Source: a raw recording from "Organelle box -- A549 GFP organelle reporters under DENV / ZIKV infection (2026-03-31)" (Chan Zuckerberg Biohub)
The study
Live A549 human lung adenocarcinoma cells, each well carrying one GFP-tagged organelle marker, are imaged in 3D every 6 h on a spinning-disk confocal in two uninfected wells, a Dengue-virus well and a Zika-virus well. The collection records organelles and label-free cell appearance over time under these conditions.

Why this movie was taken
It is one of nine fields of the EEA1 marker in the Zika-virus well (D3); Dengue (C3) and uninfected (A3, B3) fields share its layout and contrast. Left: GFP-tagged EEA1, marking early endosomes, as a maximum projection that may not span the cells' whole depth (reduced in size, gamma 0.7; brightest parts can saturate). Right: label-free phase, one plane, reconstructed from brightfield. Scale 0.352 µm per pixel. Four frames, at 0, 6, 12 and 18 h after the first; filming began a few hours after virus was added, exact delay and dose not given. No channel reports which cells are infected. Cells can move, divide or detach unseen between frames. Bleaching, drift and focus are uncorrected. The field was not chosen for what it shows and may be uneventful.

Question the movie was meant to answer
In a Zika-virus-treated well, do the EEA1-GFP pattern and the cells' number, shape and appearance in phase change over 18 h, and if so how?

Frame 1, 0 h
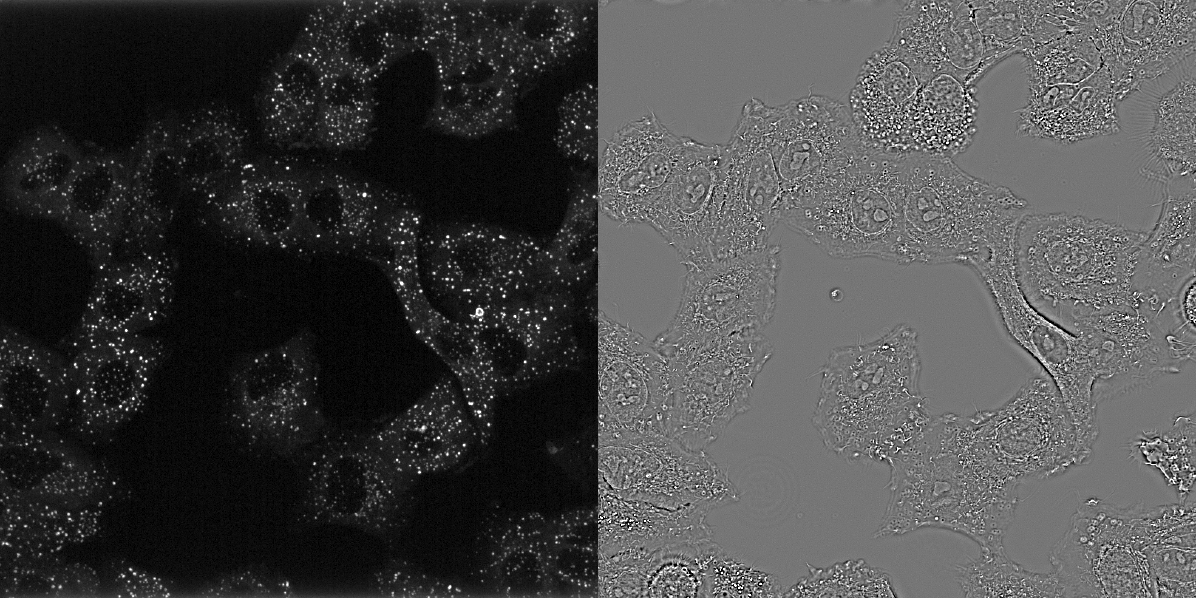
These A549 cells are sorting endocytosed cargo through many separate early endosomes. EEA1 cycles between the cytosol and endosome membranes, where it binds Rab5 and the lipid PI3P and tethers vesicles before they fuse; cargo is then recycled or sent on toward lysosomes. Here EEA1-GFP shows both pools: discrete puncta throughout the cytoplasm and a faint cytosolic haze, with the nuclei left dark. In other work, Zika virus reaches EEA1 endosomes within minutes of uptake and fuses in acidic late endosomes (PMC6500006), then replicates on remodelled ER. Filming starts a few hours after virus was added, so much of the first entry may be over, and the series mainly asks whether later infection alters endosomes or cell health.

Most cells look healthy: they form a loose, subconfluent network, flat and spread, with clear nuclei and nucleoli in phase. Endosomes are dispersed, not collapsed beside the nucleus. One EEA1-coated ring, about 2 µm across, stands out among the small puncta; it is probably an enlarged endosome or macropinosome, and a similar ring occurs in an uninfected field. Two neighbouring cells are packed with phase granules, and a few rounded cells at the margins could be dividing or detaching. One ragged, contracted cell at the margin has weak EEA1 haze and almost no puncta, so it may already be failing. None of this identifies an infected cell, so this frame serves as an early reference, not an uninfected baseline.

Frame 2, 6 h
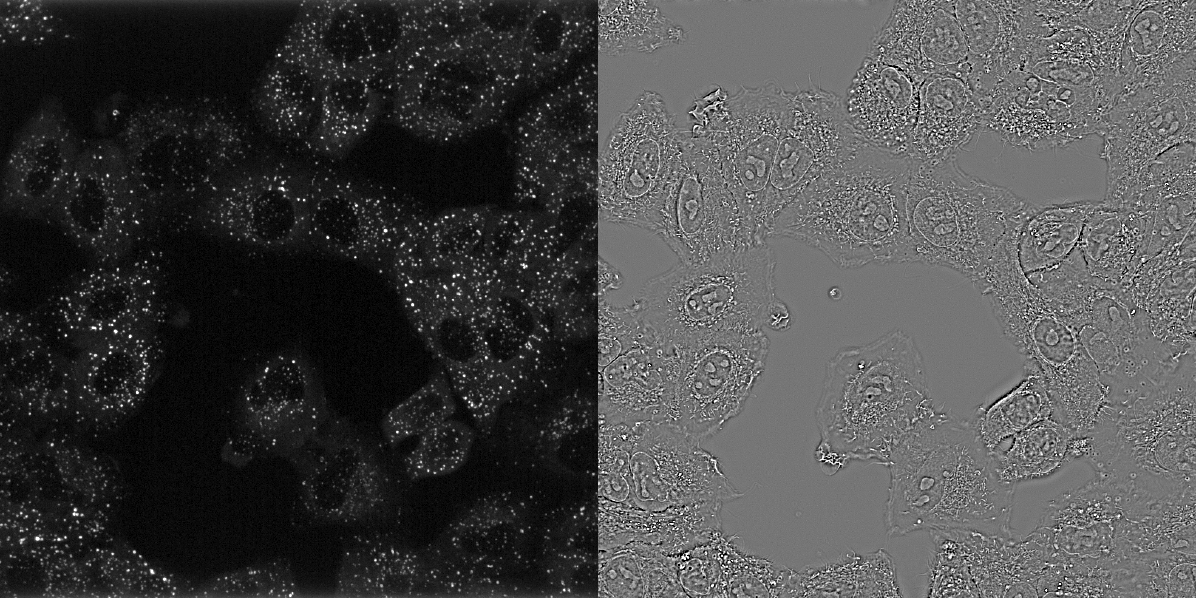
The cells are still growing and spreading, and their early endosomes keep the same dispersed organisation; the area covered by cells has risen from about 64% to 76%. Where single spread cells lay, two sites now hold compact pairs: one at the margin of the open gap, the other in the cluster that faces it across the bridge. Both are probably daughters re-spreading after mitosis, though division fell between frames and migration could also bring cells together. Each member of the pairs carries many EEA1 puncta, as expected if endosomes are shared out at division. The stretched cell between clusters has lost its narrow shape as its neighbours closed up. Flat cells with ordinary EEA1 puncta now occupy the place of the ragged, puncta-poor cell, which has either re-spread or been lost and replaced.

The EEA1-coated ring is gone; it probably shrank, fused or matured and shed EEA1, as macropinosomes typically do within minutes to an hour. The granule-rich pair remains attached, one partner already less granular, arguing against imminent death. Small blebbed bodies sit at several cell edges; at least one beyond a cell's edge carries a faint EEA1-GFP haze, so it is probably a shed cell fragment, perhaps apoptotic, and not foreign debris. Nothing here shows a clear virus effect; early infection can be invisible to this marker.

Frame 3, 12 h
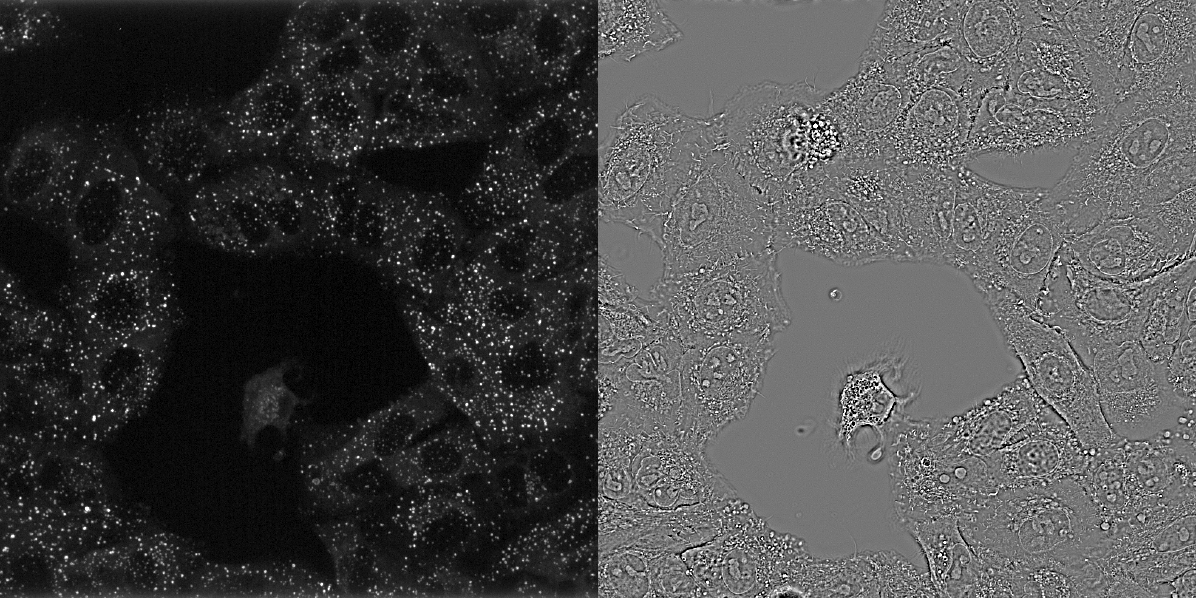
One cell is now failing, while the surrounding sheet keeps spreading. The flat cell in the open gap, probably the same one seen there at 6 h, has shrunk by roughly 40% in footprint into a dense, granular body trailing retraction fibres and blebs, as a dying cell detaching from its substrate would. Its brightest EEA1 puncta have about halved in contrast while its haze has more than doubled. Shrinkage and greater thickness would concentrate cytosolic EEA1, but neither readily dims puncta, so some EEA1 has probably left endosome membranes. In other cells, blocking PI3P synthesis releases EEA1 within minutes (PMC8946653); loss of PI3P or Rab5 signalling here is a guess. The ragged outline argues against mitotic rounding. Zika can damage A549 cells, but one failing cell does not identify the virus as the cause.

The compact pair inside the far cluster has apparently flattened into the sheet, supporting post-mitotic re-spreading; the pair by the gap is still partly thick. The upper gap has narrowed. A cell near the upper bridge now carries a clump of large refractile vesicles with little EEA1, so they are not early endosomes: late vacuoles, lipid, or a corpse lying on it or engulfed. Refractile clumps also occur in an uninfected field. Elsewhere EEA1 puncta remain abundant and dispersed, so there is no field-wide endosomal change.

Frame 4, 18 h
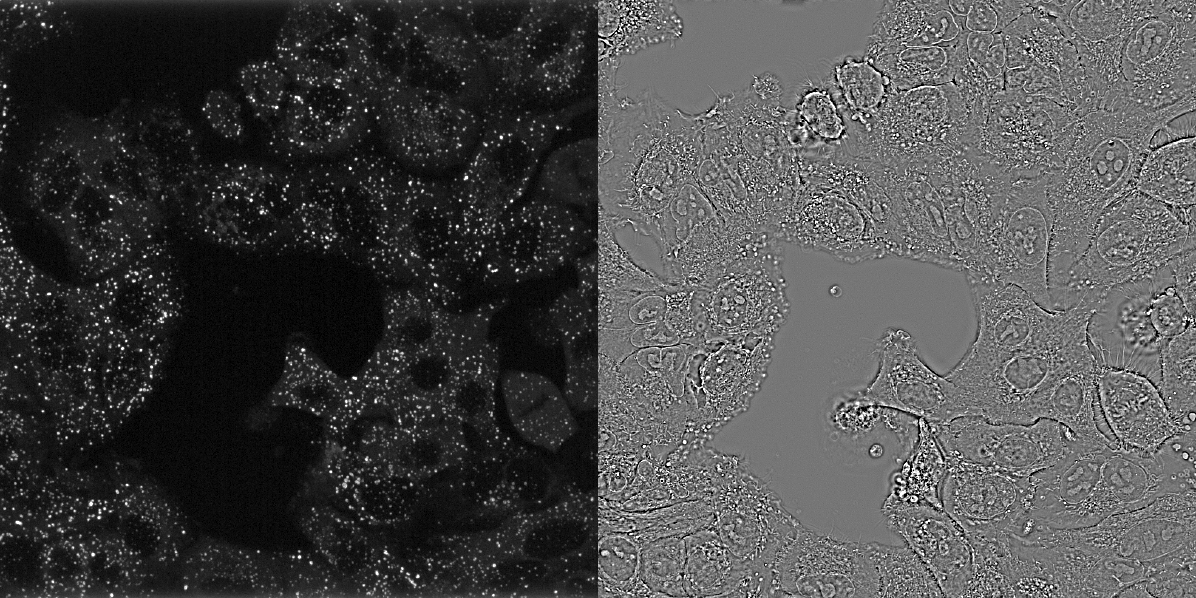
Division and cell damage now appear side by side. By a newly opened cleft in the sheet, an oval cell is probably in metaphase: a dark bar where chromosomes would exclude EEA1-GFP crosses its bright cytoplasm, and retraction fibres fan from its edge. It keeps scattered EEA1 puncta at nearly the density of its neighbours, but bright ones are about a third as common. Lowered PI3P synthesis in mitosis could release some EEA1, and rounding could raise the haze; in other cells EEA1 vesicles stay dispersed in the mitotic cytoplasm (PMC6163544). A rounded, apparently mitotic cell in an uninfected field looks similarly hazy, so this needs no virus. Another hazy, rounded cell at the field's margin may be dividing too.

At the open gap, the failing cell has apparently collapsed into a small, granular remnant with faint EEA1, consistent with death. Close by, a second cell at the gap's margin has contracted into a wedge crammed with refractile vesicles up to about 3 µm wide, none clearly ringed by EEA1; its EEA1 is mostly haze. A blebbed body lies in the cleft. Near the upper bridge, two compact, rough cells now lie at the vesicle clump's site; both keep EEA1 puncta, so they could be daughters or detaching cells.

Elsewhere cells advance into the central gap with dispersed endosomes. Injury remains local and cannot be assigned to Zika.

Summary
These A549 cells sort endocytosed cargo through many separate early endosomes, where EEA1 binds Rab5 and PI3P and tethers vesicles before fusion. At 0 h, EEA1-GFP marks dispersed puncta over a faint cytosolic pool, plus one enlarged ring that is absent by 6 h. Through 18 h most cells keep this organisation while spreading and closing gaps, so the early-endosome network looks broadly stable. Compact pairs at 6 h, one apparently flattened by 12 h, suggest division and re-spreading. An oval cell at 18 h is probably in metaphase; it keeps scattered EEA1 puncta, mostly dim, over a brighter haze.

Damage stays local. One ragged cell is already puncta-poor at 0 h. The cell in the open gap is spread at 6 h, shrunken with hazy EEA1 at 12 h, and apparently a faint remnant at 18 h, when a second cell at the gap's margin is contracted and crammed with refractile vesicles. Near the upper bridge, refractile vesicles at 12 h give way to two compact, rough cells at 18 h. Growth and cell loss therefore run together, without visible field-wide collapse.

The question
The movie answers this largely for the population, not for infected cells. EEA1 puncta stay dispersed: their density rises only about a tenth over 18 h and their typical brightness is little changed. Three uninfected fields show the same small rise in density. Cell cover grows from about 64% to 85%; the uninfected fields gain 15 to 22 points and two other Zika-well fields 14, so growth is not visibly slowed. A rough count of visible nuclei rises from about 37 to about 56, so division contributes, with migration. Most cells remain flat and join a denser sheet. Clear departures are local: the shrinking cell at 12 h, its probable remnant and the vesicle-packed cell at 18 h, and compact or rounded cells, at least one probably dividing. Uninfected cells also show rounding, granule packing and refractile clumps. No channel marks infection and few fields were compared, so neither damage nor stability can be attributed to Zika. The window may also be early: in A549 cells given about one infectious virus per cell, impedance began to fall near 24 h after infection (PMC9431523).

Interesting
1. EEA1 haze rises in both the failing cell (12 h) and the probable metaphase cell (18 h), while bright puncta become weaker or scarcer. Endosomes may lose EEA1 by different routes: failing PI3P or Rab5 signalling in one, mitotic control in the other. The pattern is clear, the mechanism uncertain, and shrinkage or thickness may contribute. Test with PI3P, DNA and caspase reporters, a cytosolic fluorophore and faster 3D imaging.

2. Several of the round, clear bodies in the sheet beside the gap at 12 h lie inside EEA1-dark nuclei and are probably nucleoli; others are globules in the cytoplasm or at cell edges, without EEA1 rings. The vesicles packing the gap-margin cell at 18 h are better candidates for late endosomal vacuoles, lipid droplets or swollen ER; Zika can cause ER-derived vacuoles in other cells (PMC9555206). Confidence in their identity is low. Test with LAMP1, lipid and ER markers plus viral-antigen staining.

3. The granule-packed pair at 0 h survives to 6 h, when one partner is already less granular, and its site holds less granular cells by 12 h. An uninfected cell becomes packed with granules at 6 h and its site is clearer by 18 h, so this is probably reversible storage or stress that needs no virus, though identity across frames is uncertain. Test with continuous tracking and lipid and lysosome dyes.

